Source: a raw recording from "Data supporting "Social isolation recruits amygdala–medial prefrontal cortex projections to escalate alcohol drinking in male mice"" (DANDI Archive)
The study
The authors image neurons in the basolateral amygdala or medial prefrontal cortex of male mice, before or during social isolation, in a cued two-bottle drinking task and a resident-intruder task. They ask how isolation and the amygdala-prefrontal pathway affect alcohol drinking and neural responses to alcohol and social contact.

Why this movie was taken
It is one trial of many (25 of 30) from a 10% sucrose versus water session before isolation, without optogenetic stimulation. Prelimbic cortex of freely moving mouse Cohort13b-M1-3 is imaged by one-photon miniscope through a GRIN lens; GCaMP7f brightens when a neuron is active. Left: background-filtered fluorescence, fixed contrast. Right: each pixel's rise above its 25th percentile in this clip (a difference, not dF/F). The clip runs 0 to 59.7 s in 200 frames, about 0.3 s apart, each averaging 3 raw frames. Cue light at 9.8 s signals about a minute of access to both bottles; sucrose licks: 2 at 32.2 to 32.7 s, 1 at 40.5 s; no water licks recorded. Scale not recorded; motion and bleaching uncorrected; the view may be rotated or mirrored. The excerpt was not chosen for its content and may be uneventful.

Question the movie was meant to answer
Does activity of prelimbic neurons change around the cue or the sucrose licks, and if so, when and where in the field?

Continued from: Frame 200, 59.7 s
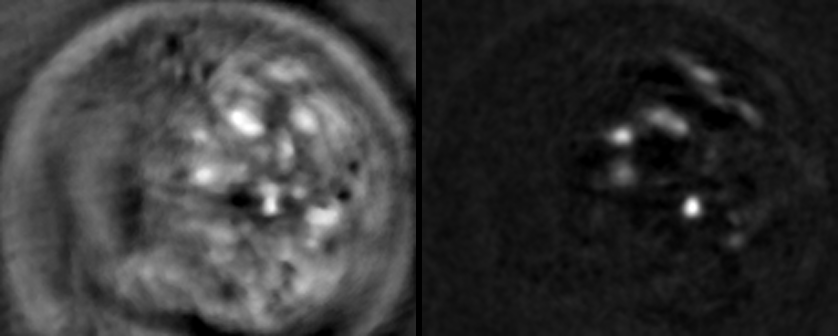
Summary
Prelimbic neurons receive cortical, thalamic and amygdala inputs. When they spike, calcium enters and GCaMP7f brightens, then fades as calcium is cleared, so each spot is a smoothed record of recent firing. Here small, changing groups took turns being active, almost all in one half of the field. Several cells were already elevated at 0 s, and others joined at 2.4 to 8.4 s. Activity was waning when the cue came at 9.8 s, and a small group rose from 11.7 to 12.6 s. Several neurons rose almost together at 17 to 18 s, then diverged: one central neuron and a late joiner stayed high for several seconds and had mostly faded by about 30 s. Two sources rose just before the first lick, and one cell began a burst at about 33.0 s, just after the first two licks. A quiet stretch followed. The most sustained late recruitment started near 45 s, strengthened at 50.7 s and continued to 59.7 s. Some sites fired more than once, including the central neuron and its compact partner. Brain motion mimicked or distorted some signals.

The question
Partly. Activity changes throughout the trial, but no burst follows the cue at once: at 9.9 to 11.4 s active cells keep fading. The nearest candidate is a patch beside a bright cell, an oblong patch and a few fainter sources, all in the active half, which rise 2 to 3 s after the cue; groups of similar size start at other times without one. Around the first licks, two sources near the margin rise from about 30.5 and 31 s, before contact, and a compact cell near the late joiner is absent at 32.7 s, clear at 33.0 s and nearly gone by 38.4 s. No clear counterpart follows the 40.5 s lick, and no other compact source clearly starts until 44.7 s. One trial cannot establish a link. The difference view also shows decreases poorly, so inhibition remains largely untested.

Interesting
1. The central neuron probably fires in two episodes, from 17.4 s and from 54.9 s. Its compact partner rises with the first and about 2.4 s before the second, and also at 2.4 and 9.6 s; most other participants differ. The pair may belong to a recurring ensemble, or overlap by chance. I am confident of the shared sites, less sure each is one cell. Motion correction, source extraction and tracking across all 30 trials would test this.

2. Some cells stay bright for many seconds, notably the late joiner, which climbs from 18.3 s and holds to about 24 s. This could reflect persistent firing that holds information about state or behaviour, or slow clearance of a large calcium load. Most transients here take 1.5 to 4 s to halve, so a slow fade alone is weak evidence; the long rises and plateaus are better evidence for sustained spiking. Spike recordings or voltage imaging, alongside behavioural video, would separate these.

3. The oblong source and the inner bright cell rise together near 45 s and again by 50.7 s, then diverge. They may share an input. A third source at the other bright cell's outer edge joins only the first event. Confidence is moderate because motion and focus changes may contribute. Motion-corrected correlations across trials, compared with time-shifted controls, would test the pairing; silencing amygdala input could then test its source.

